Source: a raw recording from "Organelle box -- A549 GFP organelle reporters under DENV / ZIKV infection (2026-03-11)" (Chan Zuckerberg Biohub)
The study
Live A549 human lung adenocarcinoma cells, each well carrying one GFP-tagged organelle marker, were imaged in 3D on a spinning-disk confocal in two uninfected wells, one Dengue-infected well and one Zika-infected well.

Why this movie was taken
It is one of 17 uninfected control fields for the EDC4 marker (wells A5 and B5; this is B5), for comparison with nine Dengue and nine Zika fields. It was not chosen for what it shows and may be uneventful. Left: GFP-EDC4, a P-body marker, as a maximum projection that may not span the full cell depth, reduced in size, gamma 0.7, brightest parts can saturate. Right: label-free phase, one plane, reconstructed from brightfield. Scale 0.353 µm per pixel. There are only 4 frames, at 0, 6, 12 and 18 h after the first, so cells can move, divide or detach unseen in between. Contrast is fixed; bleaching, drift and focus are uncorrected. Fields of one well may overlap. No virus was added here; in infected wells filming began a few hours after virus addition, dose not given.

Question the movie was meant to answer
Without virus, how are GFP-EDC4 signal and cell appearance distributed among cells, and do they change over 18 h?

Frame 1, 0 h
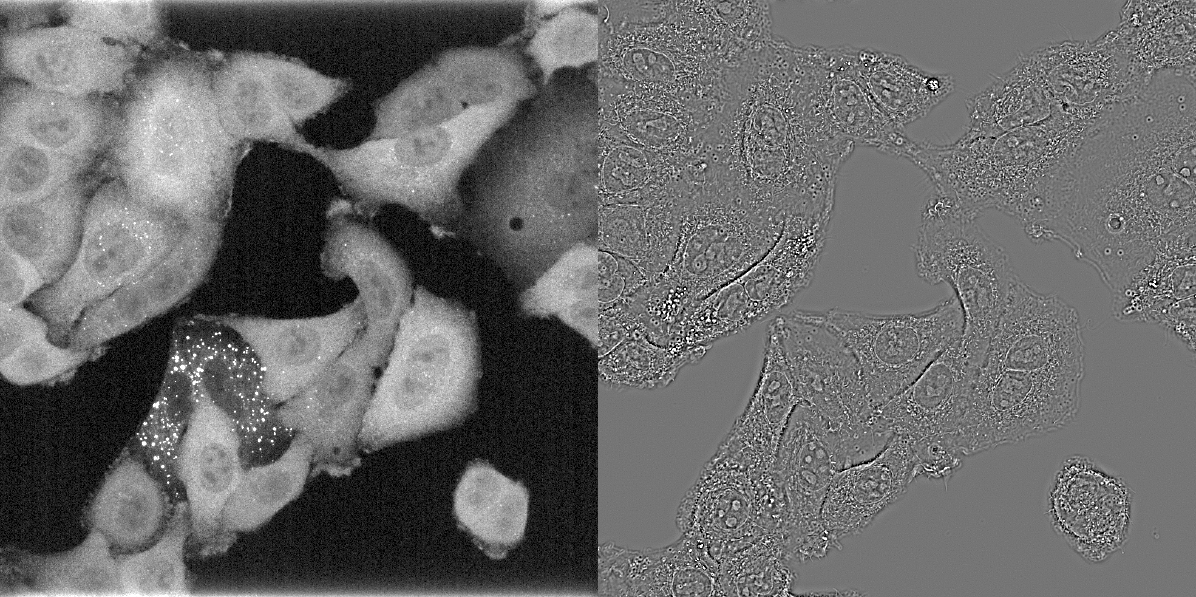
These A549 lung epithelial cells carry GFP-EDC4, a scaffold that in other work links the decapping enzyme DCP2 and its activators to the exonuclease XRN1. With translationally repressed mRNAs, these proteins condense into P-bodies, which exchange components with the cytosol and change with translation, stress and cell cycle. Flaviviruses such as Dengue and Zika can disturb P-bodies, so this uninfected field tests how much the marker varies on its own.

At the start, that variation is already large. Most cells hold the signal diffusely, with few or faint puncta. One patch in the lower cluster, apparently two adjoining cells or one binucleate cell, instead concentrates EDC4 into dozens of bright puncta over a dim cytoplasm and signal-poor nuclei; a cell in the upper-left sheet shows an intermediate pattern. The punctate patch looks attached and ordinary in phase, so overt damage does not explain it. Different tag expression or integrity, or a different RNA-metabolic state, could. Because full-length GFP-EDC4 should be too large to diffuse passively into nuclei, the haze over nuclei in diffuse cells may include cleaved GFP, autofluorescence or out-of-focus cytoplasm.

The cells form subconfluent, spread islands with open space to migrate into. A broad, dim cell and a compact, isolated one add to the heterogeneity.

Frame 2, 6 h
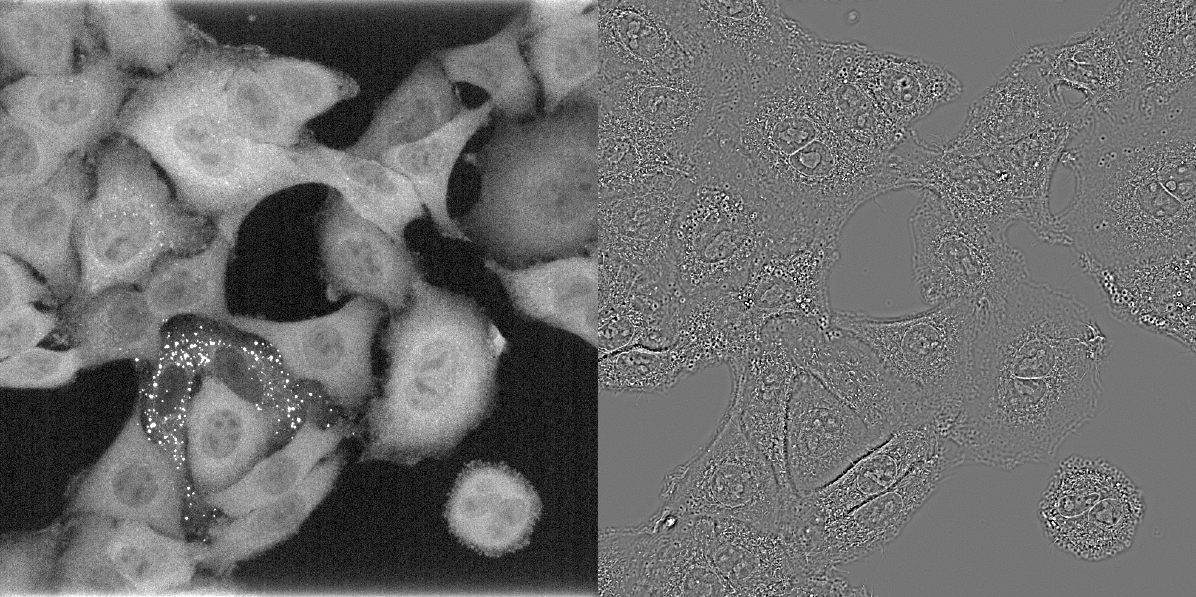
The islands are joining as these uninfected cells spread and migrate: the upper-left sheet now meets the lower cluster, and the curved cell has rounded out against its upper neighbours, so the open space between them has become a smaller, smooth-edged gap. Cells are probably crawling into free space and forming contacts where they meet; open substrate falls from about 37 to 27% of the field.

The punctate patch still carries over a hundred bright EDC4 puncta above dim cytoplasm, while adjoining cells remain diffuse despite close contact. This favours a lasting cell-specific difference, such as tag expression or integrity, over a brief stress response, although individual P-bodies could have turned over unseen. The patch extends protrusions containing puncta, so it remains motile. Its two nuclei have drawn apart from about 15 to 23 µm and lie in cytoplasm of different granularity in phase. That leans toward two apposed cells, although EDC4 shows no clear border between them.

Elsewhere the faint puncta have thinned by more than half while the diffuse signal fell by less than a tenth. The intermediate cell keeps some. Other uninfected fields show the same early thinning, so it is not peculiar to these cells.

The isolated cell is larger, and phase now resolves two nuclei. EDC4 already dipped over two areas inside it at 0 h, so it was probably binucleate, or a freshly divided pair, from the start.

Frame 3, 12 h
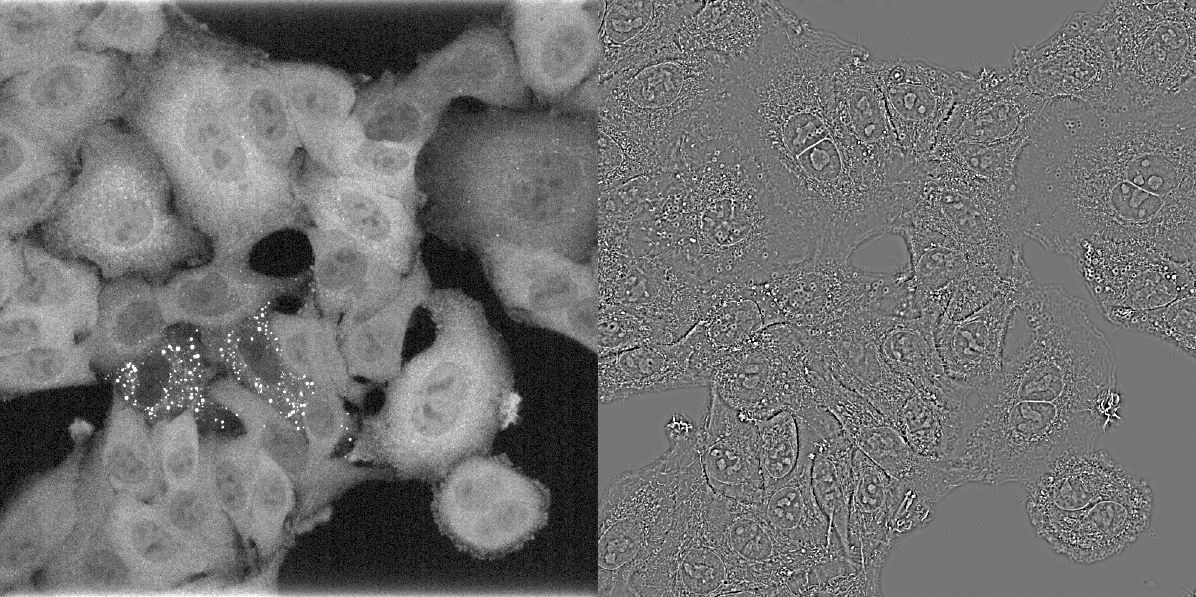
The punctate EDC4 patch has resolved into two groups of puncta, each surrounding its own signal-poor nucleus, with a nearly puncta-free strip between them and a diffuse neighbour wedged into it from below. The nuclei are now about 37 µm apart, against 23 µm at 6 h. This strengthens the case for two neighbouring cells, although late cytokinesis or one stretched binucleate cell is possible. Both keep dozens of puncta over dim cytoplasm while diffuse neighbours crowd against them, as expected if they are sisters inheriting the same tag state, though their ancestry was not filmed.

The intermediate cell's brighter puncta have nearly gone, while those of the punctate patch keep their number and brightness. A whole-field loss of focus or strong bleaching would have dimmed both, so P-body dispersal or a local change in height is likelier.

The lower cluster now holds more, smaller cells, several in side-by-side pairs with sharp borders in phase. Division probably contributed, along with cells moving in. Spreading and migration have shrunk the enclosed gap to roughly half its former width, about a fifth of its area.

The compact cell has moved up against its large neighbour and still holds two nuclei within one outline, which favours lasting binucleation over cytokinesis about to finish.

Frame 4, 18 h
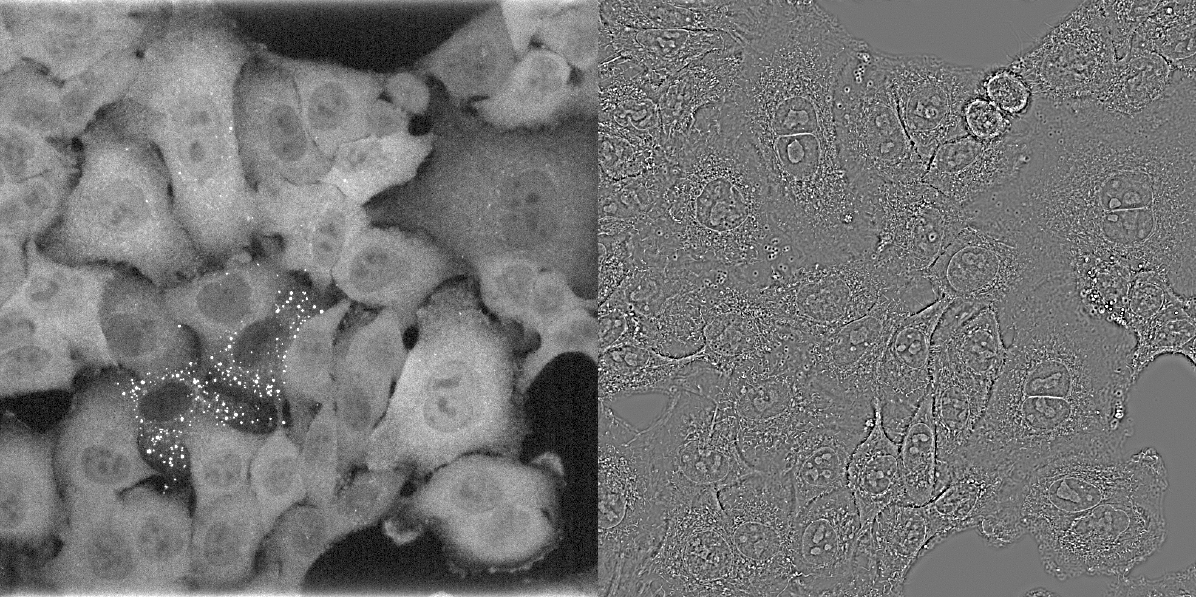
The uninfected cells keep closing the layer, leaving about 9% of the field open, half as much as at 12 h. The enclosed gap beside the punctate cells has filled in, and only a thin cleft separates the large binucleate cell from the broad, dim cell. The isolated binucleate cell has flattened against its neighbour and extended ruffled margins, keeping both nuclei, which strengthens lasting binucleation. Three larger cells also keep paired nuclear profiles split by a straight line in phase, probably tightly apposed nuclei or one deeply grooved nucleus.

In the upper sheet, two small, rounded cells now touch where flat cells lay at 12 h. They are probably daughters finishing division, though rounding before death could look similar. They show no bright EDC4 puncta, which fits P-body disassembly in mitosis seen in other cells (PMC3534667) but does not test it, because most cells here are diffuse too.

The punctate cells have elongated and shifted, and puncta again run along a band between their two nuclei, which stay about 40 µm apart. Renewed contact between two cells would give this band, as would one stretched binucleate cell, so the count stays open with two cells the likelier reading. Over a hundred puncta persist above dim cytoplasm while adjoining cells stay diffuse, supporting a stable cell-specific state across 18 h rather than a spreading response. Individual P-bodies cannot be followed at this interval.

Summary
These uninfected A549 cells spread, migrate and probably divide until separate islands form an almost continuous layer; open substrate falls from about 37 to 9% of the field. In other work, EDC4 scaffolds mRNA-decapping proteins, which condense with repressed mRNAs into P-bodies. Here GFP-EDC4 shows two main patterns from 0 h: most cells are diffuse with few or faint puncta, while one patch holds over a hundred bright puncta over dim cytoplasm and signal-poor nuclei.

By 6 h the upper sheet meets the lower cluster around an open gap, and faint puncta outside the patch have thinned by more than half. By 12 h the gap has narrowed, more and smaller cells fill the cluster, and the punctate patch has two groups of puncta. By 18 h the gap is closed and puncta again run between the nuclei. Those nuclei have moved from about 15 to 40 µm apart, so two cells are likelier than one, without proof. The patch changes shape and position throughout but keeps its pattern. An isolated compact cell, probably already binucleate at 0 h, shows two nuclei clearly from 6 h, joins its neighbour by 12 h and flattens by 18 h. Two small, rounded cells at 18 h suggest recent division, though no mitosis was caught.

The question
Largely answered for this field. Without virus, GFP-EDC4 is very uneven: all four frames show one strongly punctate patch among mostly diffuse cells, and that contrast lasts 18 h. Faint puncta elsewhere do change: they decline, mostly in the first 6 h, while the diffuse signal falls by only about 13% over the movie. Three other uninfected fields, one from this well and two from another, show the same decline and no comparable punctate patch. Bright puncta here persist, so a field-wide loss of focus or strong bleaching is unlikely to explain it all; dispersal of small P-bodies, or bleaching of autofluorescent granules, remains possible. Cell appearance changes too: cells crowd together and open space shrinks, while most remain attached and spread, without obvious widespread death. These few fields cannot give the frequency of punctate cells, and six-hour gaps hide P-body turnover and cell lineage. For the infected comparison, neither puncta in a few cells nor falling faint puncta would by itself indicate infection.

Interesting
1. The punctate cells may be the ones carrying intact GFP-EDC4, whereas diffuse neighbours, with signal over their nuclei, may hold cleaved GFP, autofluorescence or a different level of tagged protein. The difference in pattern is clear, its cause a guess. Sorting or cloning both types, then genotyping, anti-GFP and anti-EDC4 blots and DDX6 or DCP1A staining, would show whether diffuse cells have P-bodies the tag misses.

2. Three large cells keep paired nuclear profiles divided by a straight line at 6, 12 and 18 h, two of them already at 0 h. Failed cytokinesis with tightly apposed nuclei is plausible, and a deeply grooved nucleus is possible. I am fairly confident of the persistence, less of the cause. Lamin and DNA staining, DNA content and imaging every few minutes would test it.

3. The faint puncta fade in all four uninfected fields examined, including ones that keep over a fifth of their area open, so closing of the layer is not required. A response to imaging, medium or growth state is possible, but confidence is low. Matched wells imaged only once at each time, at set densities and with an untagged control, would separate light exposure from culture age and autofluorescence.

